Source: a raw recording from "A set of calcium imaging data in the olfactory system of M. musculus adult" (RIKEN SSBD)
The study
In vivo two-photon GCaMP imaging of the adult mouse olfactory system, covering sensory neuron cell bodies, their axon terminals in glomeruli, and mitral/tufted (M/T) cells. The collection was made to compare activity during nasal airflow (natural breathing, artificial sniffing or continuous flow) and during odors at several dilutions.

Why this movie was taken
It is one repeat (trial 4, field posterior2) in a series with nasal airflow at rates 100, 200 and 300 (probably mL/min); here the rate is 100. M/T cell dendrites in glomeruli are filmed; the GCaMP variant is not recorded. Both panels show the same 509 x 509 µm field, 1.99 µm per pixel. Left: fluorescence in gray, brighter when calcium rises. Right: dF/F against the mean of 0-9 s, blurred by 4 µm: black no change, red to yellow to white increases, blue to cyan decreases. 104 frames, 0.429 s apart, 0.0 to 44.2 s, as a 3-frame running mean. Airflow times are not recorded; onset at about 13 s is only inferred from sampled trials, and the offset is unknown. There is no motion or bleaching correction, and sniffs are not resolved; fast flicker or banding may be aliasing.

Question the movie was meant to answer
Does the calcium signal in M/T dendrites change during nasal airflow at this rate, and if so when, where and in which direction?

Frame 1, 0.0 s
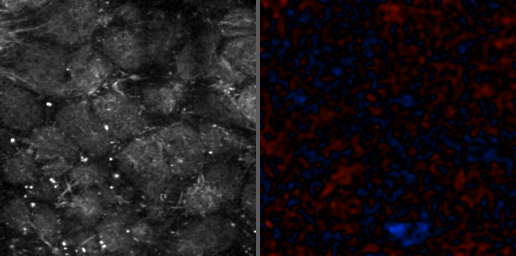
The mitral and tufted (M/T) cells of the olfactory bulb spread their apical dendrites into glomeruli, and those dendrites carry the calcium signal here. The GCaMP-filled tufts pack into rounded territories, mostly about 60-100 µm across, close to the median glomerulus of about 78 µm in adult mice (PMC12686850). One large central territory reaches about 140 µm and may hold more than one glomerulus. Darker gaps between them probably hold unlabelled periglomerular cells and vessels. Fine dendritic branches are resolved in a few glomeruli, while the scattered, very bright specks may be debris or autofluorescence rather than active dendrites.

From other work, each glomerulus collects axons from sensory neurons expressing one odorant receptor. Their glutamate excites the tufts, directly and through external tufted cells (PMC6709216), while periglomerular and short-axon cells inhibit them. Many sensory neurons also respond to the mechanical force of air, so flow without added odor can drive this circuit, and the M/T output may rise or fall depending on the balance of excitation and inhibition. The experiment tests this at the lowest flow rate of the series.

The network is now at rest, before the inferred airflow onset: most glomeruli sit near their own baseline, with only fine-grained, noise-like variation. One glomerulus beside a densely branched tuft is coherently below its 0-9 s mean, so its dendrites probably become more active later in the baseline, showing spontaneous or breathing-related fluctuation.

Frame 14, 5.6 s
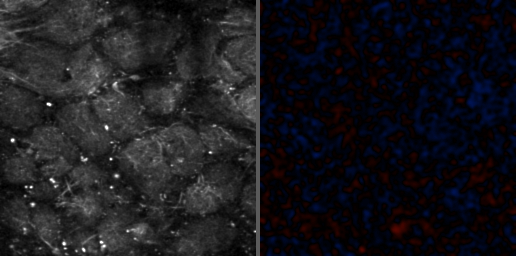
The M/T network is still in its resting state, but the glomerulus that started below its own mean has recovered, supporting the earlier guess that its activity would rise within the baseline. Its dendrites stay low at 0.9 s, reach about baseline by 1.7 s, and by 4.7-5.6 s a compact tuft in it sits modestly above the mean and looks brighter in the raw fluorescence. The rest of the glomerulus only returns to near baseline.

Calcium in this tuft therefore climbs over seconds, well before the inferred airflow. That suggests a slow spontaneous change in input, perhaps from breathing or external tufted cells, or release from local inhibition. A small focal shift bringing more of the tuft into the plane is also possible, since motion is uncorrected.

Elsewhere, weak patches come and go between frames without staying in any glomerulus, so no other territory shows a sustained response. This sets the background against which airflow effects must be judged.

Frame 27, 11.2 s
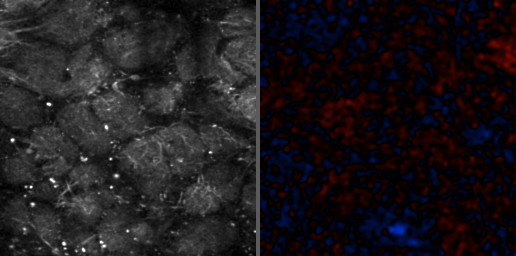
The compact tuft that had climbed during the baseline now loses its calcium signal. It is still slightly above its mean at 7.3 s, then falls below by 8.6 s and stays low through 11.2 s, and its dendrites fade in the raw fluorescence too. The fall takes about a second, after a slower rise, and comes before the inferred airflow, so it probably reflects spontaneous loss of excitatory drive or renewed periglomerular inhibition. A small tissue shift may contribute, because several bright specks also change between 8.6 and 10.3 s. However, the tuft stays low at 11.2 s, when those specks have mostly settled.

Other glomeruli show only brief changes: one at the field edge rises at 8.6 s and has largely faded by 9.4 s. At 11.2 s another edge glomerulus and several central territories sit weakly above baseline, but one frame cannot separate this from ongoing fluctuation or an early response to air.

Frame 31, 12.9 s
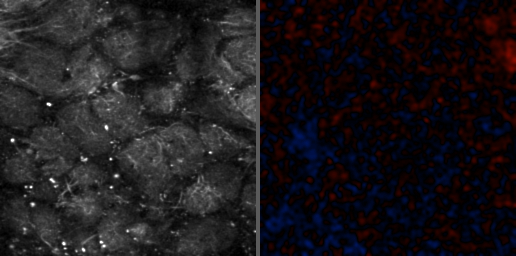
The compact tuft regains its calcium signal before the inferred airflow. It is still low at 11.6 s, clearly weaker below baseline at 12.0 s, and near baseline by 12.4-12.9 s, when its dendrites are brighter again in the raw fluorescence. A rise, fall and recovery confined to this tuft fits slow spontaneous changes in its excitation or local inhibition, although a small focal shift could still contribute.

Other glomeruli fluctuate separately. The densely branched tuft dips slightly at 12.0-12.4 s and recovers, while a glomerulus in the upper centre is weakly raised over the same moments, then fades. The weak central elevation at 11.2 s does not last, so it was probably ongoing fluctuation. The edge glomerulus weakens, then is raised again at 12.9 s.

At 12.9 s a glomerulus on the opposite side drops modestly below baseline. This could be the start of airflow suppression, but it is no larger than the resting fluctuations.

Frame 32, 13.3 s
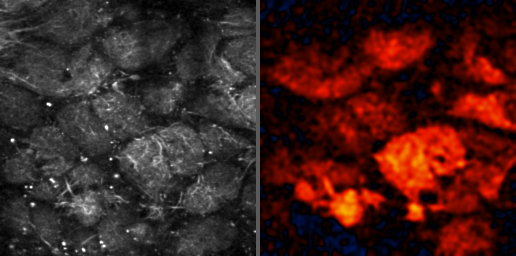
The M/T network now switches from resting fluctuation to a broad excitatory response, matching the inferred airflow onset. Within one frame, calcium rises together in many glomeruli, most strongly in the large central territory, a small glomerulus with radiating dendrites and a compact spot just beyond the central one. Territories along the upper and side regions rise less, and several barely change.

The increases follow glomerular outlines, and individual dendrites brighten in the raw fluorescence while the bright specks hold position, so calcium entry explains this better than movement. The running mean blurs onset by about a frame and may understate the first amplitude.

Air probably drives mechanosensitive sensory neurons, whose glutamate excites the tufts with help from external tufted cells. Uneven strength probably reflects receptor identity and local inhibition.

The glomerulus that dipped at 12.9 s is no longer low, so that was probably fluctuation. A different patch below the small glomerulus is weakly below baseline, too faint to call suppression yet.

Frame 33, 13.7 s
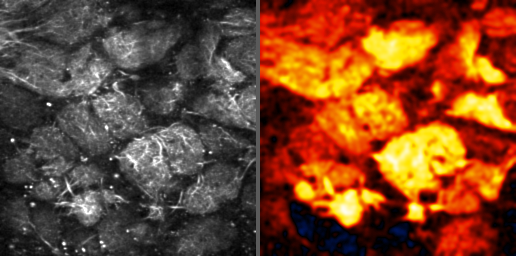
The excitatory response deepens and spreads across most of the M/T network. The glomeruli that led at 13.3 s climb much further, and the upper territories, including some that had barely responded, now rise strongly as well. In the centre, two adjoining glomeruli separate: one fills with bright dendrites, while its neighbour rises less across a narrow, weaker seam. These borders, with dendrites brightening in place in the raw fluorescence, fit receptor-specific input better than tissue movement. Sensory drive is probably being amplified by external tufted cells, although the running mean could stretch a faster onset into this ramp.

Not every glomerulus is recruited. A territory at the side edge stays near baseline, perhaps because its sensory neurons respond weakly to air or local inhibition cancels their drive. A territory near the lower edge gains little. The patch below the small glomerulus remains below baseline and another weak dip appears beside it, making lateral inhibition through periglomerular or short-axon cells more plausible, though both are still faint.

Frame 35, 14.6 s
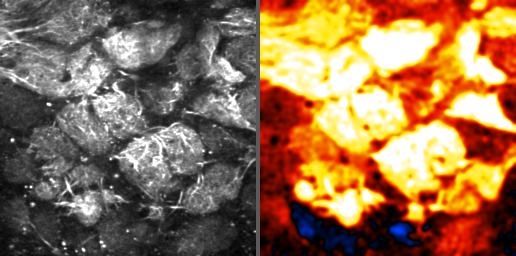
The excitatory response peaks at different times across the M/T network, while a smaller suppressed zone becomes convincing. Calcium still climbs through 14.2 and 14.6 s in the central pair, the upper and the upper-side glomeruli, and the later upper territories nearly catch up. The glomeruli that led are already at or past their peak: the large central territory gains almost nothing after 14.2 s, the small glomerulus with radiating dendrites levels off and the compact spot beyond the central one falls by about a fifth. The lower-edge glomerulus also loses about a quarter, and a side-edge territory loses about a third of its smaller rise. Early responders may adapt or recruit local inhibition sooner, while sustained sensory drive and external tufted amplification probably continue elsewhere. Many glomeruli reach the display ceiling, hiding their relative peaks.

A patch below the small glomerulus stays below baseline. The neighbouring dip deepens at 14.2 s and persists: it is the compact tuft that fluctuated before airflow, now about as low as any of its resting troughs. The same two territories dip at this time in three other repeats at this rate, whereas their resting fluctuations do not repeat, so real suppression by flow is more likely than flicker or a focal shift. Lateral inhibition is one cause. Loss of glutamate drive is as likely: in odor experiments M/T suppression was nearly always matched by reduced glutamate input (PMC8059884).

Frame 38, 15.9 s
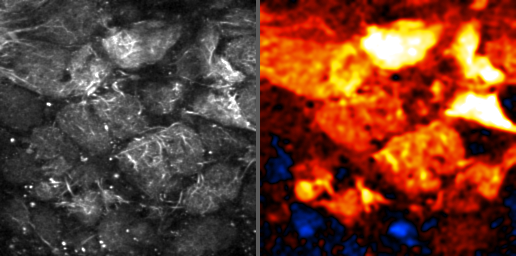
The M/T network has passed its peak, and its excitation now falls at glomerulus-specific rates. Calcium slips at 15.0 s, then drops faster through 15.4 and 15.9 s in the central pair, the large central glomerulus and the broad upper-side territory, where dendrites dim in place. The stronger member of the central pair loses more, so the two end nearly equal. The upper glomerulus and two along the opposite side stay strongly active, although the display ceiling could hide early decline.

Airflow may have stopped, or feedback inhibition and sensory adaptation may be cutting a transient onset response despite continued air; without the offset time these cannot be separated. The persistent glomeruli probably receive longer drive or less inhibition, or simply peaked higher.

The two suppressed patches persist as excitation wanes. The compact tuft that fluctuated before airflow now sinks to about 20% below its mean, lower than the 12-13% of its resting troughs, so its silence is unlikely to be just another spontaneous dip. The side-edge territory, which had risen by about a fifth near 14.2 s, also dips below baseline from 15.4 s. Such excitation followed by suppression could reflect delayed inhibition or a loss of resting drive, though this dip is still faint.

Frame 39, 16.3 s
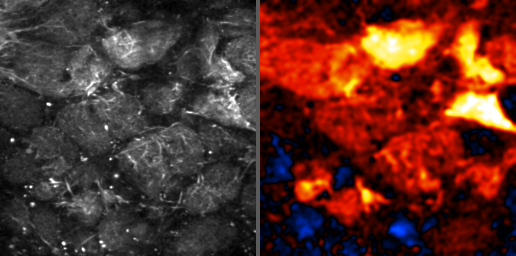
The M/T network keeps losing excitation, and the loss now reaches glomeruli that had held out. In one frame the large central glomerulus and the central pair drop well toward baseline while dendrites dim in place, and the upper-side territory falls too. The upper glomerulus comes off the display ceiling, so its decline is now visible, while the opposite-side glomerulus still largely saturates. So rapid a fall suggests calcium entry has dropped sharply and dendrites are mainly clearing calcium, whether air stopped or inhibition cut the drive. Within the central glomerulus, a few thicker dendrites stay above the surrounding fine tuft, perhaps because they clear calcium more slowly or peaked higher.

Suppression becomes more widespread: the side-edge dip persists and strengthens, and a small territory on the central glomerulus's inner flank, which had risen by over 70% two seconds earlier, falls below baseline. The opposite flank is so far below baseline only in patches. Lateral inhibition may be outlasting excitation, or these tufts may have lost their resting drive; fading out-of-focus fluorescence could also unmask dips already present. The two established suppressed patches barely change.

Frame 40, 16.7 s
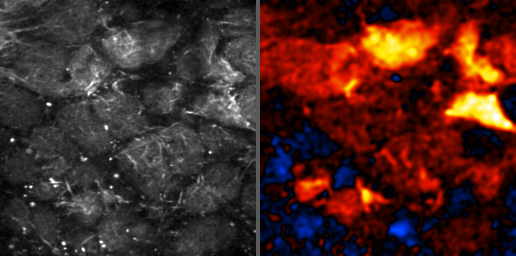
The M/T network continues to clear its calcium, and even the most persistent glomeruli are now clearly declining. The opposite-side glomerulus, nearly saturated at 16.3 s, now comes mostly off the display ceiling, and the upper glomerulus falls further. Both still far exceed the central pair and the large central territory, whose fine tufts are close to baseline. A decline shared across glomeruli suggests a common loss of drive, with peak height and local inhibition probably setting how long each stays active. Thicker dendrites in the central territory, and a short dendritic segment in the upper-side one, still stand above the surrounding tuft, supporting slower clearance or a higher peak there.

Suppression spreads as excitation fades: a territory between the side-edge dip and the central pair, near baseline at 16.3 s, falls coherently below it. Lingering periglomerular or short-axon inhibition could explain this, as could waning out-of-focus signal exposing an existing dip. The established suppressed patches hold steady.

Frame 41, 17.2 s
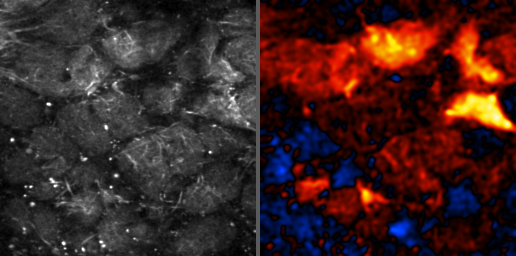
Suppression now takes over another glomerulus while excitation continues to drain from the M/T network. The densely branched tuft on the lower flank of the large central territory, only patchily below baseline at 16.7 s, falls across most of its outline, and the weakly excited strip beside it fades to near baseline. Because the dip fills a glomerular outline that was clearly excited at 14.6 s, local periglomerular or short-axon inhibition, or loss of its resting drive, is more likely than noise. Waning out-of-focus fluorescence could still contribute, and one frame cannot exclude spontaneous fluctuation. The dips between the side edge and the central pair also deepen slightly.

The central pair is now close to baseline, and the thicker central dendrites are dimming toward the surrounding tuft, consistent with delayed clearance rather than renewed firing. The upper and opposite-side glomeruli remain the most active, but each loses about a fifth to a quarter of its remaining calcium in this step, much the same fraction as the central territory. They therefore still share the common decline, and stand out mainly because they started it higher or later.

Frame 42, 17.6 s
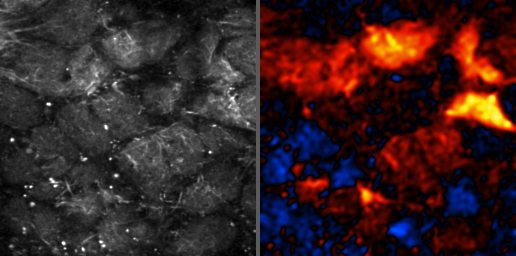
The M/T network's excitation decays more slowly now, with activity concentrated in a few glomeruli. The upper glomerulus loses less than a tenth of its calcium and the opposite-side one about a seventh, so the steep fall of 15.4-16.7 s is becoming a slow tail. GCaMP and calcium clearance could produce such a tail, but some continuing sensory or external tufted drive to these glomeruli is also plausible. The small lower glomeruli keep fading.

The large central territory stops falling: its tuft holds weakly above baseline and a thicker dendrite stands out slightly more than at 17.2 s. This weakens the reading of simple delayed clearance there and hints at residual input, although the change is close to flicker.

Between these active territories, the glomerulus below the upper one sinks to baseline, with patches just under it. The dip in the densely branched tuft persists across its outline, so spontaneous single-frame fluctuation is now less likely and lingering suppression more so. The patch below the radiating glomerulus instead begins to ease toward baseline, so suppression does not end everywhere together.

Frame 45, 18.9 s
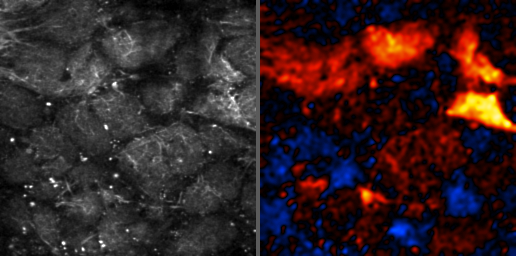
The M/T network is now in a slow tail in which glomeruli part ways: the opposite-side glomerulus holds its calcium almost unchanged from 17.6 to 18.9 s, while the upper glomerulus keeps dimming gradually. Passive clearance should lower both, so the holdout probably still receives sensory or external tufted input. This would fit airflow continuing after an adapting onset response, but self-sustained glomerular activity or a small focal shift could also explain it.

The large central territory slips closer to baseline and its thicker dendrite stands out less by 18.9 s, so the hint of residual input there at 17.6 s was probably flicker.

Suppression diverges as well. The patch below the radiating glomerulus, one of the first to be suppressed, returns almost to baseline by 18.9 s, so inhibition there is easing or its drive is recovering while other glomeruli stay low. The compact tuft that fluctuated before airflow remains about 20% below its mean, and the densely branched tuft and the territory between the side edge and the central pair hold their dips. Between the active glomeruli, a patch dips below baseline from 18.0 s and persists, although waning out-of-focus signal could unmask so weak a dip.

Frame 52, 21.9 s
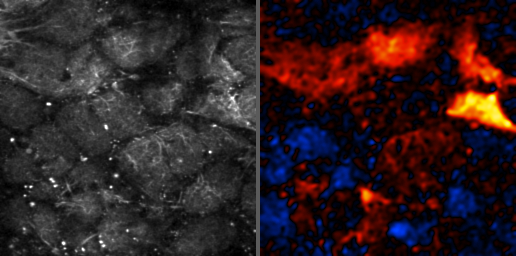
The M/T network settles into a sustained, glomerulus-specific pattern. Dendrites of the opposite-side glomerulus hold high calcium throughout, and those of the broad upper-side territory and the upper glomerulus stay moderately raised. The last two sag to about 20 s and partly recover by 21-21.5 s, as the opposite-side and central territories do slightly; a common wobble of this kind suggests shared sensory input, perhaps changing with slow or unresolved breathing. Common GCaMP variants usually decay within a second or two, so activity lasting about 6 s past the shared fall argues against clearance alone. Continuing airflow onto slowly adapting sensory neurons is a likely source, though self-sustained external tufted activity remains possible.

The large central territory keeps only a weak, fluctuating elevation, while the central pair is at baseline with faint dips.

Suppression also diverges. The territory between the side edge and the central pair becomes a more coherent dip by 21.9 s, whereas the dips in the densely branched tuft and in the compact territory across from it gradually weaken. The lowest patch, the compact tuft that fluctuated before airflow, stays silent. The patch below the radiating glomerulus has instead crossed slightly above baseline since about 20 s, so its suppression has ended while flow-associated excitation persists. A bright speck below the upper-side territory fades over the interval, so slight focal drift may contribute to these small changes.

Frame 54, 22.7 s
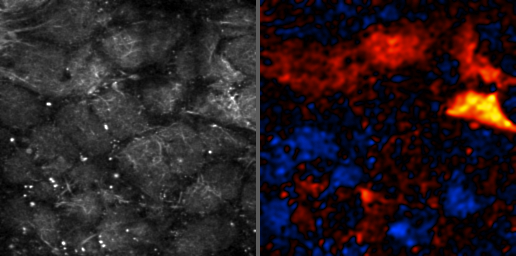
The M/T network loses more of its sustained activity, while one glomerulus resists best. Calcium falls by about a third in the upper glomerulus and nearly as much in the broad upper-side territory, and the large central territory's weak elevation breaks up toward baseline by 22.7 s. The opposite-side glomerulus loses only about a tenth, although the strip just above it dims by about a quarter. Such selective persistence still fits continuing input to that glomerulus, while weakening sensory drive or further adaptation probably lets the others fade. One such step could also be slow fluctuation.

The suppressed glomeruli barely change. The densely branched tuft is only one or two percent lower, which is within its resting variation, and the compact pre-flow tuft and the dips toward the side edge hold. Suppression that stays level while excitation shrinks is not simply proportional to the excitation still visible, though a few active glomeruli could be enough to maintain it. Bright specks stay in place, so a field-wide lateral shift is a less likely explanation than local changes in drive or inhibition.

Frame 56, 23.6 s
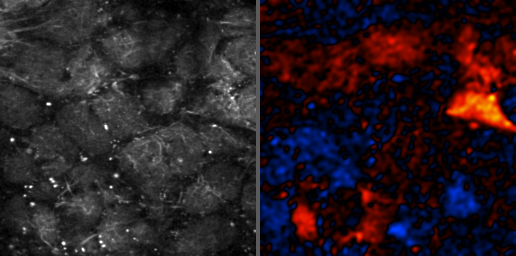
One glomerulus abruptly becomes active while the remaining flow-associated excitation weakens. Beside the glomerulus with radiating dendrites, a compact territory near baseline at 22.7 s rises weakly at 23.2 s and gains calcium across its tuft by 23.6 s, with its dendrites brightening in place. This is the patch that was suppressed from airflow onset and returned to baseline by about 19-20 s. In three other repeats at this rate the same territory rises at the same moment, so its burst is probably locked to the flow rather than spontaneous. Release from inhibition, an off response of its sensory neurons or a rebound of external tufted cells could drive it. The neighbouring bright specks hold position, making a focal shift less likely.

The opposite-side glomerulus, which had resisted decline, now loses about a quarter of its calcium, almost all after 23.2 s, and the upper glomerulus dims with it. A shared drop suggests that common sensory drive is waning, although both remain active and one step could be slow fluctuation.

Suppression persists in the densely branched tuft and in the lowest patch, the compact tuft that fluctuated before airflow. The dip between the side edge and the central pair becomes slightly shallower and more diffuse, so inhibition there may be easing, but the change is small.

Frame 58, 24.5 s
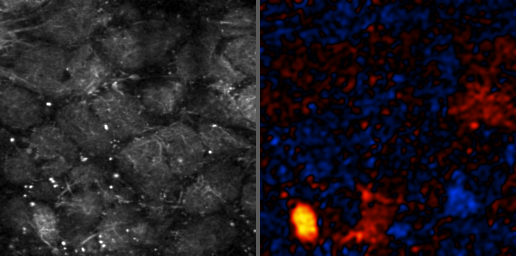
The M/T network now loses most of its remaining flow-associated excitation together. From 23.6 to 24.5 s the opposite-side glomerulus drops from roughly 43% to 10% above baseline, the upper glomerulus reaches baseline and the broad upper-side territory nearly does, with dendrites dimming in place. A shared collapse after several seconds of plateau suggests sensory drive was withdrawn, so airflow probably stopped near 23-24 s, about 10 s after the inferred onset. If so, the 15-17 s fall was adaptation or feedback inhibition during continued air. The same collapse at the same time in three other repeats supports an imposed event.

Suppression also eases: the dip between the side edge and the central pair breaks up and the lowest patch, the compact tuft that fluctuated before airflow, begins to recover, as expected if flow-driven inhibition is relaxing or resting drive is returning. The dip in the densely branched tuft persists.

The territory beside the radiating glomerulus instead climbs strongly throughout, tripling its signal, while a lower territory between it and the pre-flow tuft barely changes. Opposite courses argue against a field-wide focal shift. A rise this well matched to the collapse, and repeated across recordings, is probably an off or rebound response, whether by release from inhibition or renewed sensory input.

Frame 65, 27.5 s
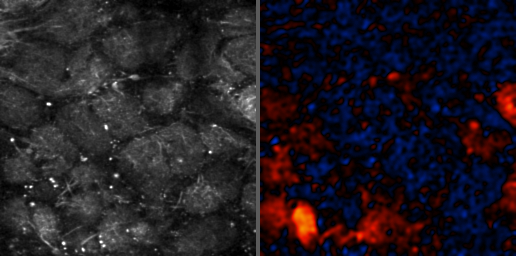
The M/T network now reverses its pattern: glomeruli excited during flow settle to or slightly below baseline, while several weakly responsive or suppressed ones become active. The opposite-side glomerulus loses its remaining calcium by 25.3 s, whereas a territory beside it at the field edge rises from 24.5-24.9 s to about 35% by 25.3 s and stays high. Side-edge territories that had been low climb gradually through baseline, the compact tuft that fluctuated before airflow crosses above its mean by about 26 s, and the lower territory beside it strengthens. The densely branched tuft lags, with a shallower, more diffuse dip that is still present at 27 s.

This reciprocal change supports airflow having stopped near 23-24 s, with tufts probably released from inhibition and some rebounding above rest. Receptor-specific off responses could also explain it. Chance spontaneous drive is less likely, because the same territories rise in the same order of size in three other repeats. Specks hold position, so focal drift is a poor explanation, though bleaching could contribute to the diffuse negative background.

The territory beside the radiating glomerulus peaks first, near 25.3 s at about 80% above baseline, then declines steadily. Its rebound is therefore larger and briefer than the slow recoveries around it, probably because its drive adapts or inhibition returns.

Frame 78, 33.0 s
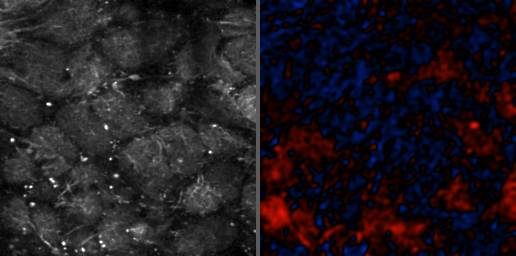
The M/T network drifts back toward rest after the probable end of airflow, but its glomeruli do so on separate schedules. The territory that burst beside the radiating glomerulus loses calcium steadily from 27.5 s, fastest by about 29 s, and is only weakly raised by 32-33 s as its dendrites dim in place. The active field-edge territory beside the opposite-side glomerulus declines in two steps, by about 28 s and again after 30 s.

The compact tuft that was silent during flow moves the other way. It keeps brightening across its small outline to about 22% above its mean near 30 s, higher than before airflow, and is still raised at 33.0 s. The densely branched tuft, the last clear dip, returns to baseline by about 28 s. Both fit slow recovery from suppression, with some overshoot in the compact tuft, although its own spontaneous rhythm could add to it.

The territory between the side edge and the central pair, suppressed during flow, also climbs from 29.2 s, is strongest near 31.3 s, then drops by 32.2 s. That comes several seconds after the inferred offset, so a slow, spontaneous burst is at least as likely as rebound. The side-edge corner territory stays active.

Weak rises in the densely branched tuft and in an upper territory at 33.0 s are small and could be fluctuation. The flow-excited central glomeruli stay near baseline, so nothing suggests renewed airflow.

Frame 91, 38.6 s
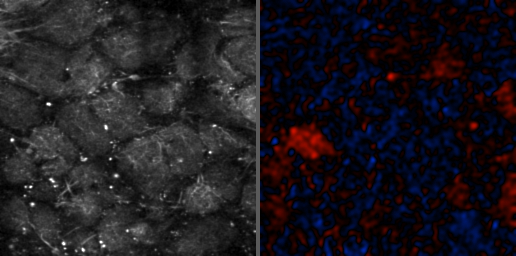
Spontaneous activity now changes hands between glomeruli, with no field-wide response. The burst beside the radiating glomerulus ends, its weak elevation gone by about 35 s. The compact tuft that had recovered after flow shuts off faster: still raised at 33.0-33.9 s, it falls to baseline by 34.8 s and slightly below by 35.6 s, then creeps back to its mean by 38.6 s. That repeats the on-off behaviour it showed before airflow. The territory next to it holds until 35.2 s and drops by 36.0 s. The corner territory declines gradually from about 34 s and is weak by 36.9 s. These staggered declines fit separate losses of local drive better than bleaching or focal drift.

The territory between the side edge and the central pair goes the other way. It weakens almost to baseline by 35.2 s, then rebuilds across its outline and is strong at 38.6 s, with brighter dendrites. This second rise, about 15 s after the probable offset, favours slow bursting over simple rebound from inhibition; external tufted cells or returning sensory input could drive it. Its time course at this stage does not match other repeats, which also points to spontaneous activity.

An upper territory rises, fades by about 36 s and returns within the same outline by 37.8 s, so the weak rise at 33.0 s was probably real slow fluctuation. The flow-excited central glomeruli stay at or slightly below baseline.

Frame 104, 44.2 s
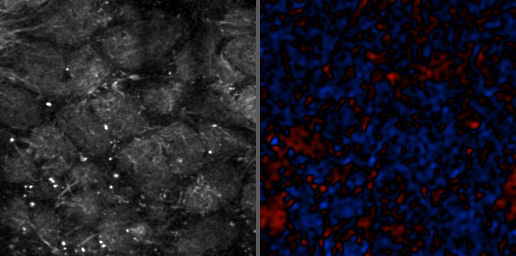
The M/T network ends the movie in modest spontaneous, glomerulus-by-glomerulus activity, with no second flow response. The territory between the side edge and the central pair loses calcium by 40.3 s, when the wider field also looks slightly lower, recovers partly and holds through 42.5 s. It then fades to a weak, patchy elevation by 44.2 s. As it declines, a territory further down that side edge, only weakly raised before, climbs at 43.3-44.2 s. These opposite courses favour separate changes in local drive over bleaching or drift, although the bursts could be linked by inhibition.

The upper territory weakens, rises again at 42.5 s and fades, supporting slow fluctuation, while a field-edge territory beyond the densely branched tuft stays weakly active.

The central glomeruli remain at or slightly below baseline, with bleaching perhaps contributing. In this trial, probable airflow therefore evoked a broad, adapting excitation with local suppression, followed after its end, about 20 s ago, by rebound in several of the suppressed glomeruli. What remains are spontaneous fluctuations about a tenth the size of the flow response or less.

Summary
Receptor-specific sensory axons excite M/T tufts in each glomerulus; external tufted cells can amplify this drive, while periglomerular and short-axon cells restrain it. From 0 to 12.9 s the dendrites rested, apart from slow local fluctuations, notably in one compact tuft beside the densely branched one. At 13.3 s calcium rose in many glomeruli together, peaking between about 14.2 and 15 s, probably because air activated mechanosensitive neurons. It fell steeply from 15.4 to 16.7 s, probably through adaptation or feedback inhibition. The opposite-side and upper glomeruli stayed active until a shared collapse from 23.2 to 24.5 s, when airflow probably stopped. Other glomeruli dipped below baseline, including the pre-flow compact tuft, which stayed about 20% low for over 8 s, deeper and longer than its resting dips. From 23.2 to about 32 s several weakly responsive or suppressed territories rose above rest. Later activity was staggered, modest and probably spontaneous.

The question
Yes, calcium changes during probable airflow, mainly upward. Flow times are missing, but three other repeats at this rate show the same onset, plateau, collapse and dips in the same glomeruli, while resting fluctuations do not repeat, so the response is locked to an imposed stimulus. Excitation begins at 13.3 s and is broad at 13.7 s, strongest in the large central, upper, opposite-side and small radiating glomeruli, where it reaches or exceeds 130-150%. By 17-22 s it averages about 70% in the opposite-side glomerulus, 44% in the upper and 8% in the central one. Decreases are smaller, about 10-20%: the patch beside the radiating glomerulus and the pre-flow tuft from about 13.7 s, then the densely branched tuft and territories toward the side edge by 17.2 s. Reproducible dips make suppression credible, but its cause is not shown. One recording each at rates 200 and 300 shows a larger central plateau, hinting at dependence on flow that needs more repeats.

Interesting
First, the opposite-side glomerulus outlasts the large central one by several seconds in every repeat. Its sensory neurons may adapt more slowly, or its inhibition may be weaker. The difference is clear; its cause is uncertain. Imaging sensory terminals and M/T dendrites together, with recorded flow times, would separate these.

Second, the densely branched tuft is excited at 13.7 s but below baseline from 17.2 s until about 28 s. Delayed inhibition outlasting excitation could explain this, but in odor experiments M/T suppression was nearly always matched by reduced glutamate input (PMC8059884), so loss of drive is a strong alternative. In the single recordings at higher rates the tuft stays above baseline through most of the flow. Glutamate imaging in the same glomerulus, then local GABA receptor block, would test it.

Third, the territory beside the radiating glomerulus is suppressed at flow onset, recovers by about 20 s, bursts from 23.2 s to about 80% at 25.3 s and fades by about 35 s. The same burst appears in all four repeats, so it is an off or rebound response rather than spontaneous bursting; release from inhibition or renewed sensory input could drive it. In the single recordings at rates 200 and 300 it stays suppressed until flow ends. Varying flow duration would show whether the burst follows the end of flow.

